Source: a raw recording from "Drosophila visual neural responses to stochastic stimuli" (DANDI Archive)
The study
The authors image neurons of the motion-detection circuit in the optic lobe of living fruit flies by two-photon microscopy during visual stimulation. They alter ion channel expression in single cell types to ask how the timing of excitatory and inhibitory inputs relates to the speed tuning of the direction-selective T4 (light edges) and T5 (dark edges) cells.

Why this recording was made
It is one of many in the collection, from a female fly labelled T4T5_GC6f_Mi1, by its label a genetic control with the Mi1 driver and no manipulation. T4 and T5 express GCaMP6f, brighter when calcium rises. Left panel: fluorescence at fixed contrast. Right panel: dF/F against each pixel's 25th percentile in this clip, from -32.9% (black) to +259.1% (white), dim pixels damped. The clip covers raw frames 1-780 of 11199, 4 averaged per frame, so about 0.31 s apart, 0 to 59.69 s, if the stated 13 Hz is right (the series header says 3 Hz). Averaging and 1 px smoothing hide faster events. Scale, stimulus and stimulus times are not stored. Stored frames appear already motion-corrected, so black margins and jumps can be artefacts; stripes or uniform flicker are probably stray stimulus light. Bleaching is uncorrected. The clip was not chosen for its content and may be uneventful.
Question for this movie: does fluorescence in the T4 and T5 neurons change during the minute, and if so where, when and for how long?

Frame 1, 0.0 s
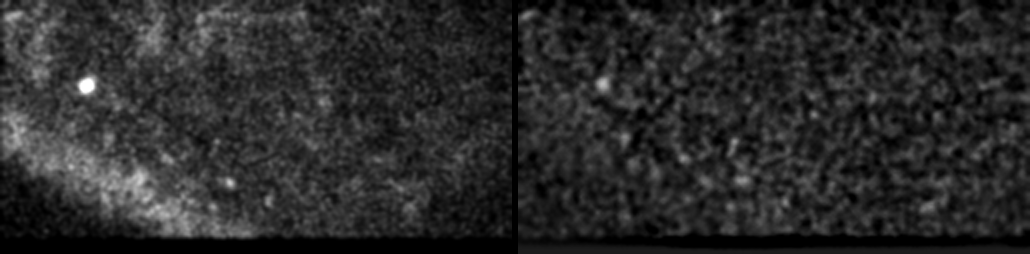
T4 and T5 neurons compute the direction of visual motion in the fly's optic lobe. From other work, T4 dendrites in medulla layer 10 combine excitation from Mi1 and Tm3 with inhibition from Mi9, Mi4, C3 and CT1, while T5 dendrites in the first lobula layer read Tm1, Tm2, Tm4, Tm9 and CT1. Because these inputs differ in timing and sample neighbouring points in space, each cell responds best to one direction and a range of speeds. Axons of both types end in four lobula plate layers, one per cardinal direction. Calcium entering during depolarization brightens GCaMP6f. This fly carries the Mi1 driver without a channel manipulation, so it should give the normal tuning against which altered flies are compared.

At the start, the labelled neurons appear largely quiet. Baseline GCaMP6f is strongest in an oblique band along one tissue edge, probably densely packed T4/T5 neurites, and weaker across the remaining neuropil. The dF/F map is mostly fine grain, as expected from photon noise with few active cells. One compact, very bright spot is modestly above its own baseline; it could be a neurite or terminal rich in indicator, or an autofluorescent body, and one frame cannot show whether it is signalling.

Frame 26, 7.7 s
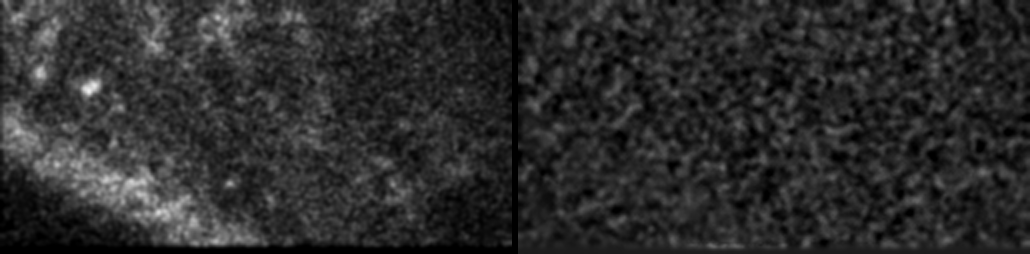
The T4 and T5 neurons show no clear calcium response in these first 8 s. Neither the dense neurite band nor the fainter neuropil rises as a group above the dF/F grain, so the cells are either receiving no effective motion input or responding too weakly or sparsely to detect after averaging.

The one sustained change is a slow loss. The bright compact body starts about 80% above its own baseline and sinks gradually, to roughly 45% near 4 s, 30% near 6 s and about 10% at 7.7 s. A smaller spot beside the band weakens over the same period, while a spot and a small patch brighten in the neuropil opposite the band. Calcium clearance from a neurite would normally be much faster than this and would not affect two separate spots together, so slow tissue movement through the focal plane fits better. Bleaching may add to the dimming, but the band hardly loses brightness. The thin dF/F line at the lower border follows the frame margin, not neurons.

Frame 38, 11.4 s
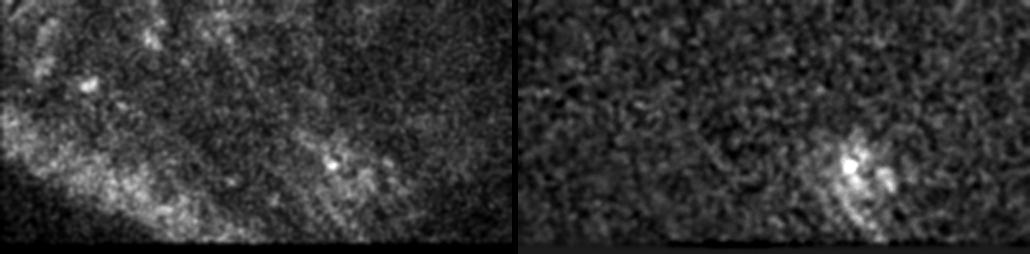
A local group of T4/T5 neurites has just taken up calcium, the first clear response in this clip. The neuropil opposite the dense band stays within the dF/F grain through 10.8 s. A faint, diffuse rise appears there at 11.1 s, and by 11.4 s a patch stands well above its baseline, with its brightest compact spot near or beyond the top of the dF/F scale and a second cluster beside it. Fine threads running from the patch to the tissue edge brighten too, so the signal occupies connected processes, probably several neighbouring axons or dendrites and their swellings.

Focus drift is unlikely to be the main cause, because the dense band and the other bright spots keep their places and brightness. Stray stimulus light would not outline fibres. Because T4/T5 arbors are retinotopic, a local visual feature moving in their preferred direction could drive such a patch while neighbours stay silent. Other control flies in this collection also respond within about a second of this moment in their recordings, so a shared, timed stimulus is more likely than spontaneous activity. Its duration is not yet known.

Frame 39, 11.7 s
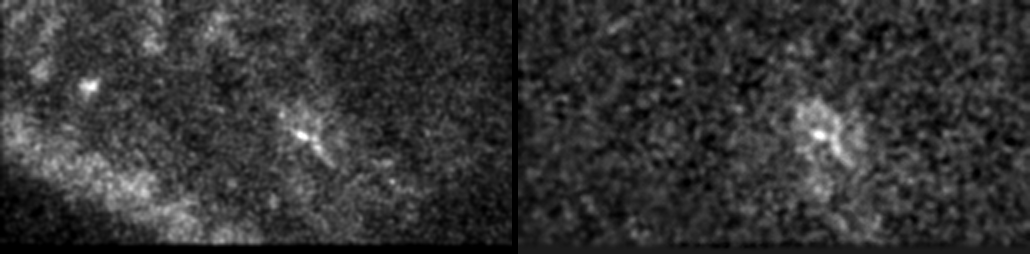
The calcium signal has moved on to a neighbouring group of T4/T5 neurites within one 0.31 s step. The neurites brightest at 11.4 s have lost about half of their dF/F, from roughly 200% to 100%, and the threads toward the tissue edge have weakened. Deeper in the neuropil, roughly parallel to the dense band, a new compact swelling and a short oblique process now stand well above baseline, within a weaker halo. The peak is smaller than before.

Bulk tissue movement does not explain this, since the band and the isolated bright spot stay put, and the active structures have a different shape rather than the same one displaced. The step fits a moving edge or bar exciting retinotopic neighbours in turn, although a stimulus appearing at separate places or a spontaneous sequence remains possible. A halving in 0.31 s is about what the indicator itself allows, since signals from GCaMP6-type indicators decay at roughly 1 to 5 per second at 20 °C (PMC5138832). The drive to each neurite is therefore brief, and calcium may fall faster than the fluorescence shows.

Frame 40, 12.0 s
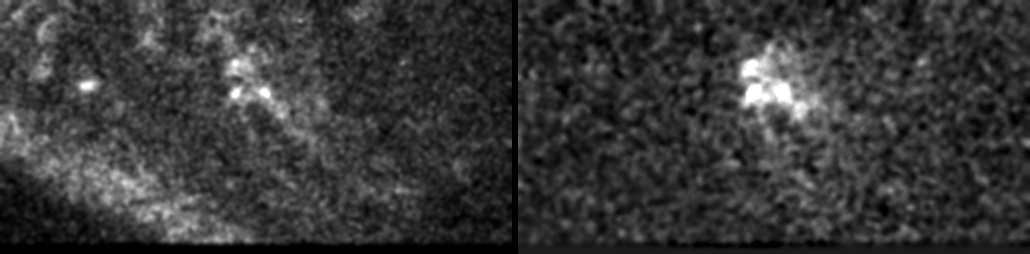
The calcium response has passed to a third group of T4/T5 neurites, and these respond more strongly than the second. At least three compact swellings, with a weaker fourth trailing toward the earlier site, now reach or approach the top of the dF/F scale. The swelling and oblique process active at 11.7 s have largely faded, leaving only a faint trail between the two sites. The new group lies next to the old one, displaced roughly parallel to the dense band, which itself stays silent.

Another adjacent step strengthens the case for a visual feature sweeping across the retinotopic array, though a spontaneous sequence is not excluded. The separate swellings are probably terminals or varicosities of several neighbouring cells driven almost together. The differing peaks may reflect how much of each active arbor lies in the focal plane, or how well the feature matches each cell's tuning. Tissue movement remains unlikely, because the isolated bright spot barely shifts.

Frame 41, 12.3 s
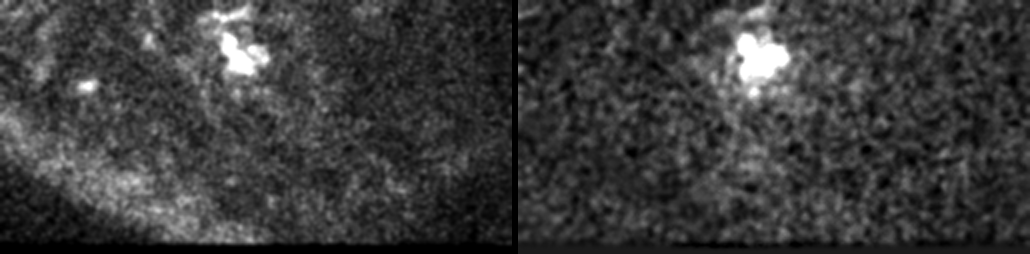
The T4/T5 response grows again, reaching its strongest and most extensive point so far. The separate swellings of 12.0 s give way to a larger, lobed cluster, much of it at the top of the dF/F scale, so its true peak is unknown. Activity has shifted away from the dense band. The outlying swellings on the side nearer the band have largely faded, with one small hot spot persisting where a swelling stood. A short process beyond the cluster also brightens in fluorescence, with a weaker dF/F rise.

The fresh rise probably means that more neighbouring neurites are being driven together, as calcium in the previous ones clears. A feature crossing the retinotopic array still fits, with a path that now curves away from the band. Tissue movement cannot account for the shift: the resting structures move far less than the gap between the two groups, and movement would not produce such strong brightening.

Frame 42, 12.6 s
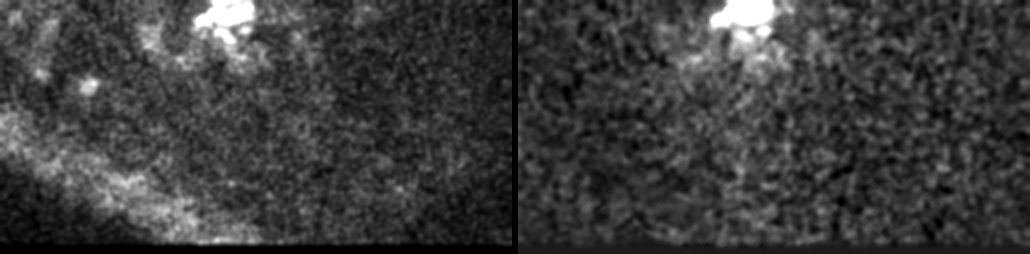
The T4/T5 response stays strong, but the active neurites now lie farther from the dense band, at the edge of the imaged field. A lobed cluster there is at the top of the dF/F scale, with two small swellings on its inner side. Because the field cuts it off, its full extent and peak are unknown. The centre of the 12.3 s cluster has fallen by about 40%, and only a patchy rise remains on its inner flank, probably residual calcium in neurites whose drive has ended. That is an ordinary pace for GCaMP6f.

The dense band now joins in weakly: its end nearest the active neuropil rises by about 15% in fluorescence, with faint brightening in the fibres between. The band and the terminals probably belong to the same cells or to retinotopic neighbours, so a feature reaching one part of visual space would excite both. The continued shift away from the band among the terminals still fits successive excitation of neighbours, and sideways movement of the tissue does not.

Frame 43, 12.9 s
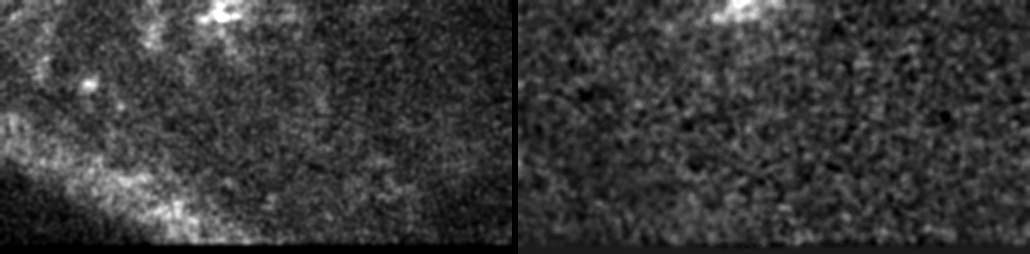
The T4/T5 response is now subsiding among the terminals, while a part of the dense band responds. The cluster at the field edge shrinks to a few small swellings, mostly below the top of the dF/F scale, and the rise where the 12.3 s cluster stood has fallen to about a quarter of its peak. No further neighbouring terminals light up, so drive to them has probably ended, leaving calcium to be pumped out, although the sequence could have continued beyond the field edge.

In the band, the small rise at its end has spread to the adjacent segment, which brightens by about 13%, while the rest of the band stays quiet. That local, moving rise is unlikely to be stray light, which would lift the whole field. The band's bright resting signal makes its dF/F small. The band is possibly the layer of T4 dendrites, with the swellings in the lobula plate as axon terminals, but nothing here identifies it. In view, the episode has lasted about 1.8 s so far, with each site strongly active for only one or two steps.

The remaining swellings are also bright at rest, so they are probably rich in indicator.

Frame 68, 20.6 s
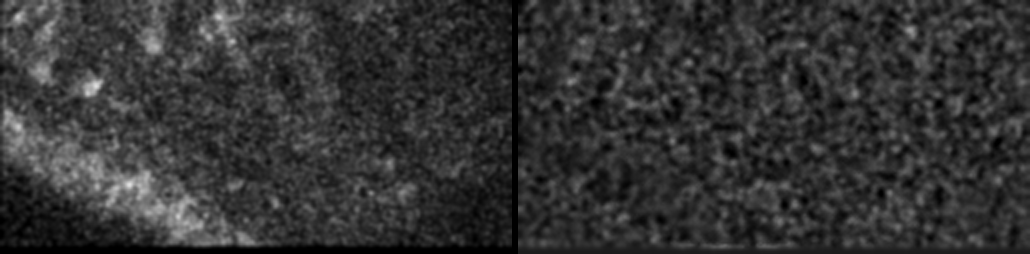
The T4/T5 neurons have returned to rest, and their calcium episode is over. The last active neurites, at the field edge, are near the dF/F grain at 13.2 s and within it by 13.5 s, so the response in view lasted about 2 s from its start at 11.1 s. No group of terminals or part of the dense band shows a comparable response through 20.6 s. The neurons have probably lost their effective motion drive, and pumps have cleared the calcium.

The whole field stays slightly brighter than before the episode, by the same small amount over neuropil and over the dark region outside the tissue. Calcium cannot raise signal where there are no neurons, so this is most likely stray light from a stimulus that became brighter around the time of the sweep and has stayed so. A bright edge crossing the screen would do this, and would excite the T4 cells, which respond to brightness increments (PMC5582866). The stimulus itself is not recorded here, so this remains an inference.

Point-like flashes at 14.2 and 16.6 s are too small and isolated to count as neurite responses and are probably detector noise.

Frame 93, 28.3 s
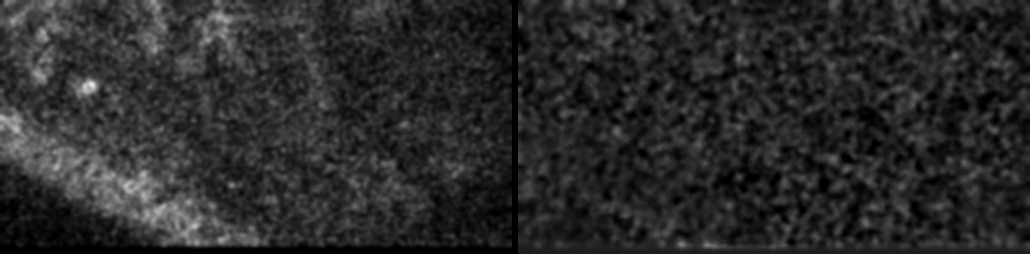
T4/T5 neurons have responded in a second ordered sweep, and are at rest again by 28.3 s. At 23.1 s a short process and a fainter neighbour, in the neuropil far along from the dense band, rise modestly. At 23.4 s swellings just beside the first become strongly active, near the top of the dF/F scale. The signal then passes inward: two small swellings at 23.7 s, only a faint trail at 24.0 to 24.3 s, and at 24.6 s a compact chain at the field edge opposite the band. The chain fades at 24.9 s and is at rest soon after, so the sweep lasted about 2 s.

It runs in the same general direction as the first sweep and ends near the same field edge, but engages mostly different neurites and is weaker, and the dense band does not join. During it the extra background light, uniform even outside the tissue, falls away. A dark edge following a bright one would explain this: T5 cells respond to brightness decrements (PMC5582866), and T4 cells would stay silent. Other control flies also respond between about 22.8 and 25 s, so a timed stimulus is much more likely than spontaneous activity. The assignment to T5 is a guess. A weak patch at 27.1 s is too close to the grain to count.

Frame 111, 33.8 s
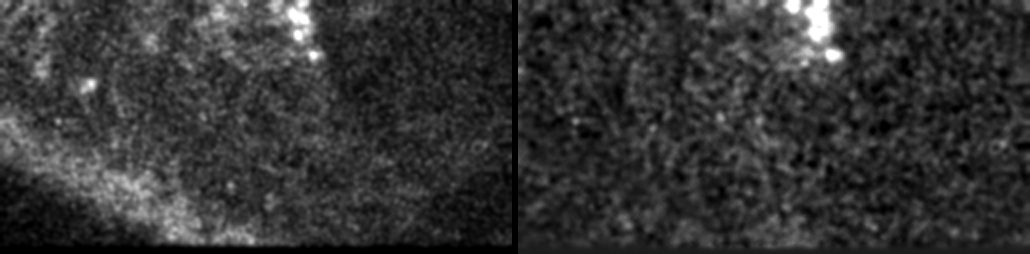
A compact group of T4/T5 neurites is strongly active again after a quiet stretch; nothing rises above the dF/F grain from 28.3 to 33.2 s. At 33.5 s the first sign is in the dense band, where the end nearest the active neuropil brightens by about 15% while the terminals show only a faint rise. By 33.8 s a chain of swellings at the field edge opposite the band is at the top of the dF/F scale, so calcium rose there within one 0.31 s step, and the band's rise has moved to its extreme end. The field edge cuts the group off, leaving its full extent and peak unknown.

The separate swellings are probably terminals or varicosities of a few neighbouring cells. The fibres between band and chain also brighten, more than the uniform background does, so band and terminals probably belong to the same pathway. In another control fly a similar band responds strongly at this time and in the first bout but not in the second, as expected if it holds T4 dendrites driven by bright edges. The uniform background light is rising again here, which fits a second bright edge.

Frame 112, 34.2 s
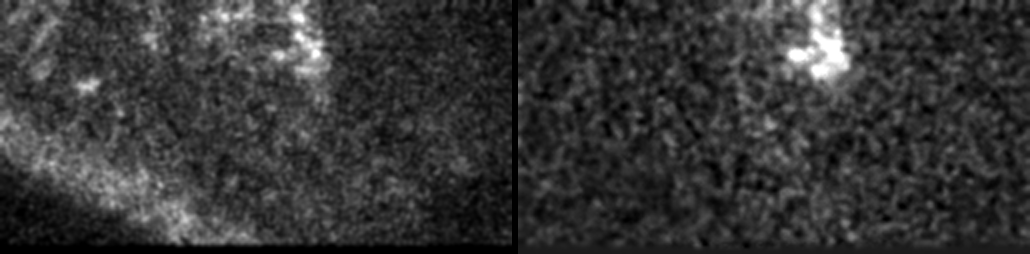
The T4/T5 response is still strong but has spread inward from the field edge, recruiting a neighbouring group of neurites within about 0.3 s. The outermost swellings of 33.8 s lose about half of their dF/F, those just inside them only a little, and they are now joined by a lobed cluster deeper in the neuropil. A separate swelling nearer the dense band also saturates, close to neurites that were only weakly raised before. Calcium is therefore probably still rising in newly driven terminals as it starts to clear from the first ones.

The isolated bright spot and band hardly move, so bulk tissue displacement does not explain the shift. An inward step fits a feature crossing the retinotopic array, roughly opposite to the outward shift that ended the first bout near 12.6 s. That could mean a feature moving the other way and a different subtype, but two moments cannot establish direction. The fibres between band and terminals remain raised, while the band itself is already close to rest, so its response was as brief as those at single terminals.

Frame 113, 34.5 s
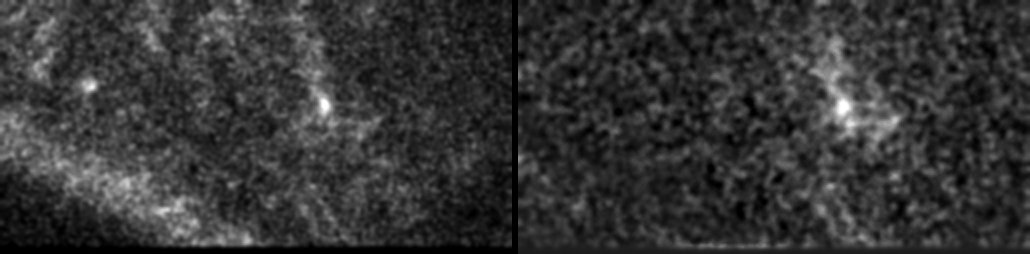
The T4/T5 response has moved one step deeper into the neuropil and become smaller. The lobed cluster saturating at 34.2 s is reduced to a trail at well under half its previous dF/F, while one compact swelling just beyond its inner end now nears the top of the scale. Thin processes branching sideways from it rise modestly, so the swelling is probably a varicosity or terminal on a connected arbor, with calcium entering there as it clears behind.

This second inward step makes a feature crossing the retinotopic array more plausible than it was from two moments, although a spontaneous sequence remains possible. Faint streaks nearer the tissue border also rise, above the grain and elongated along fibres that are visible at rest. They probably are the neurites serving the active terminals, since brightening in this fibre zone has shifted in step with the terminals since 33.5 s. The loss from the cluster, somewhat over half in one step, is within the indicator's own speed and needs no focal shift.

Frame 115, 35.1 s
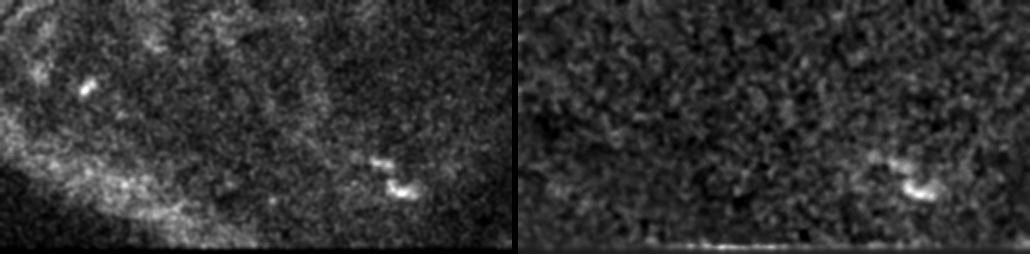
The calcium response keeps travelling through successive T4/T5 neurites, now well inward from the field edge where it began, along an oblique path. By 34.8 s the swelling dominant at 34.5 s has lost about half its dF/F, while a curved process just beyond it rises only moderately. By 35.1 s that process has faded too, and two short, elongated swellings farther along are active, the outer one near the top of the dF/F scale. A faint rise at this outer site one step earlier suggests calcium had begun to enter before the strong response.

With several ordered steps over about 1.3 s, a feature sweeping across the retinotopic array is now the better explanation, in the direction opposite to the two earlier sweeps. T4 and T5 subtypes prefer one of four directions and end in separate lobula plate layers (PMC5582866), so a reversed sweep would probably excite other cells, and the active neurites here are indeed mostly different ones. The uneven strength could reflect tuning, or how much of each arbor lies in focus. The fibres that brightened at 34.5 s have faded, as expected if they served the terminals active then.

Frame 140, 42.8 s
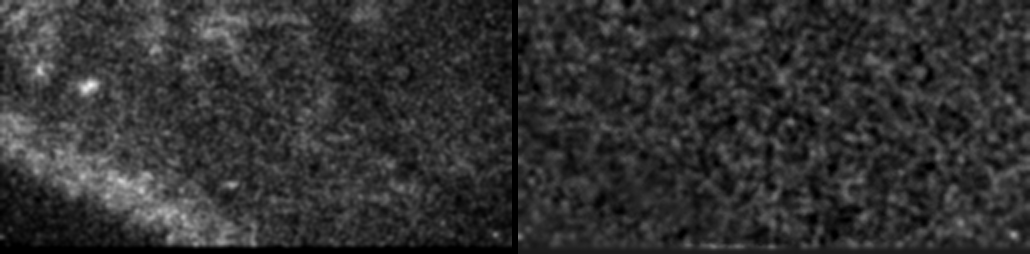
The T4/T5 neurons are silent again, and the sweep of calcium through successive neurites has ended. The two elongated swellings active at 35.1 s have faded to a third at 35.4 s and are within the dF/F grain by 35.7 s, and no further group responds through 42.8 s. In view, the episode lasted about 2 s from its first faint sign at 33.5 s, much like the two before it. The resting neurites stay visible, so focal drift cannot account for the ending. Drive has probably stopped and calcium been pumped out, although the feature could have moved on to cells outside this plane.

The uniform background stays slightly raised after this sweep, as it did after the first, again including the dark region outside the tissue. The stimulus screen was therefore probably brighter from here on, which fits a bright edge having passed. Sweeps have so far begun at 11.1, 23.1 and 33.5 s, and other control flies respond in the same windows, so a recurring, timed stimulus is now likely, although its content is not stored. The dense band, after its brief response near 33.5 s, is at rest.

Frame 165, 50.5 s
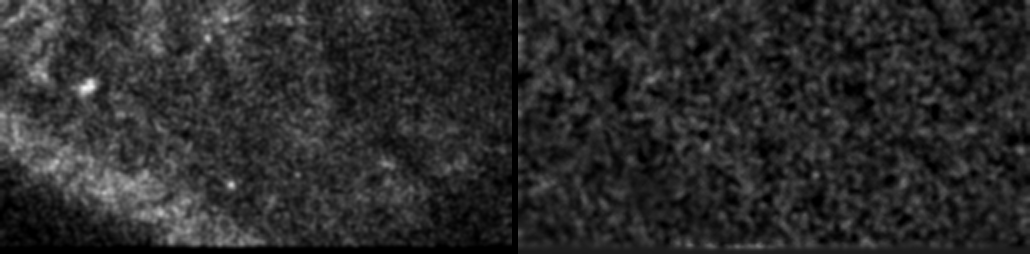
The T4/T5 neurons respond in a fourth, much weaker sweep. At 45.8 to 46.2 s neurites at the field edge opposite the dense band rise by about 50%, at 46.5 to 46.8 s the rise has moved inward to a thin, bent process and a small patch beside it, and a doubtful trace lies farther along at 47.1 to 47.4 s. These are the places the third sweep crossed, in the same order, though at roughly a fifth to a quarter of its strength. The order and the match with that path make a small calcium rise more likely than a focal shift. Other control flies respond at the same time, several of them strongly.

The dense band stays silent, and the uniform background light falls during the sweep, as it did during the second. A dark edge moving in the direction of the third sweep would fit, driving T5 cells that are sparse or poorly focused in this plane, but this is inferred.

At 49.2 to 50.2 s a long thin fibre beyond the isolated bright spot brightens modestly, to about 45% dF/F, without any terminals responding in view. It may be an axon whose arbor lies outside the plane, although a slight focal change is not excluded. All is quiet by 50.5 s.

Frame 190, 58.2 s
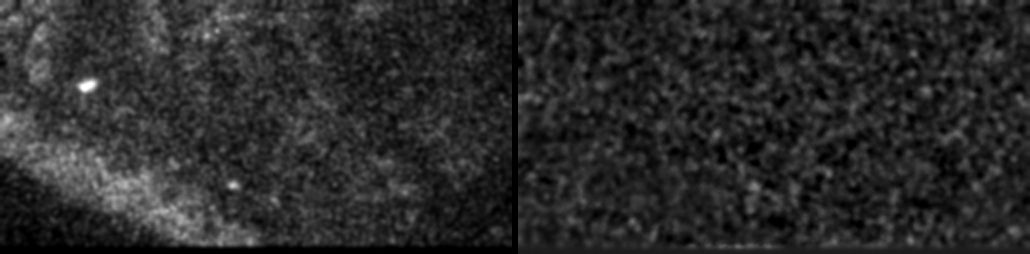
The T4/T5 neurons remain at rest, with no calcium response in any group of terminals. From 50.5 to 58.2 s neither the dense band nor the neuropil opposite it, where the strong bouts occurred, rises above the dF/F grain; at most the thin fibre beyond the isolated bright spot stays marginally raised until about 51 s. Faint specks change from one moment to the next without outlining a process. The isolated bright spot becomes more compact without a clear dF/F rise, so this is more likely a slight return to focus than signalling.

The resting neurites stay faintly visible in their usual places, so loss of the focal plane does not explain the silence. The cells probably lack effective motion drive here, as in the earlier quiet stretches, each of which lasted roughly 8 to 10 s between sweeps. The uniform background light is at its low level, as between the second and third sweeps, and begins to rise again only near 58 s. If that light comes from the stimulus, a bright edge may be starting to cross the screen before it reaches the part these neurons view.

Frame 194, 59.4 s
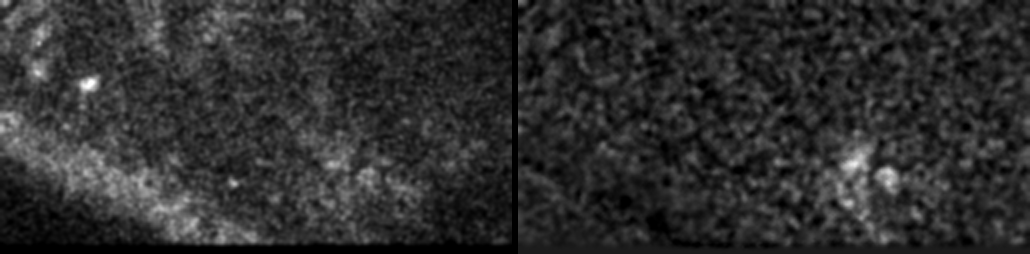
T4/T5 neurites have just taken up calcium, ending the silence, and they are largely those that opened the first sweep. No group stands above the dF/F grain from 58.2 to 58.8 s, and at 59.1 s there is only a doubtful faint patch farther from the dense band. By 59.4 s an irregular patch with trailing strands and a separate rounded swelling rise together beyond the band's end, at the place, and in nearly the pattern, of the response at 11.4 s. The rise is moderate, somewhat below that one, with a compact peak of about 160% against 200%.

Re-exciting the same neurites 48 s later is what a repeated stimulus would do to retinotopic, direction-tuned cells, and would be an unlikely coincidence for spontaneous activity. The background light is rising again, as it was at the first sweep, so a bright edge is again a reasonable guess. The weaker response may reflect adaptation or a slightly different focal plane. The duration is unknown, because the clip is nearly over.

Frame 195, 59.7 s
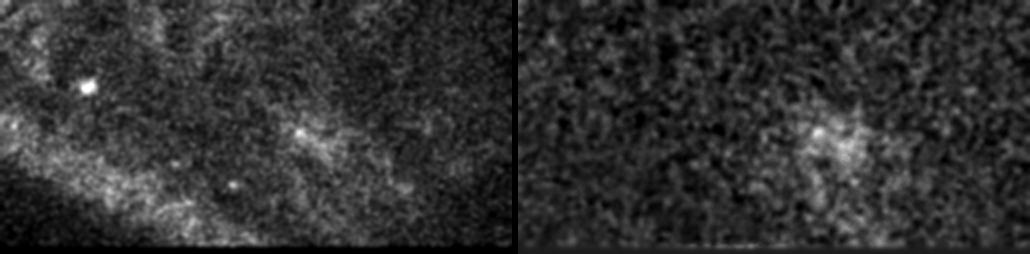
The T4/T5 response is still under way as the clip ends and has passed to neighbouring neurites. The rounded swelling active at 59.4 s is back near the dF/F grain and the patch beside it has faded by about a third. A broader, diffuse group now rises moderately next to it, toward the middle of the neuropil, with one small brighter swelling. Calcium is probably entering several newly driven arbors, partly out of focus, as it clears from the first ones. This is the same step, to the same place, that the first sweep made between 11.4 and 11.7 s, so although one step is short, it probably is the start of the same sweep.

Over the minute, the neurons responded in five bouts beginning near 11.1, 23.1, 33.5, 45.8 and 59 s, the fourth weak. The four complete ones lasted about 1.5 to 2 s, with each site strongly active for a few tenths of a second; the first two ran toward the field edge and the next two inward. The dense band joined only the first and third, weakly and briefly. A recurring moving stimulus, probably alternating bright and dark edges, fits, but its timing is not stored.

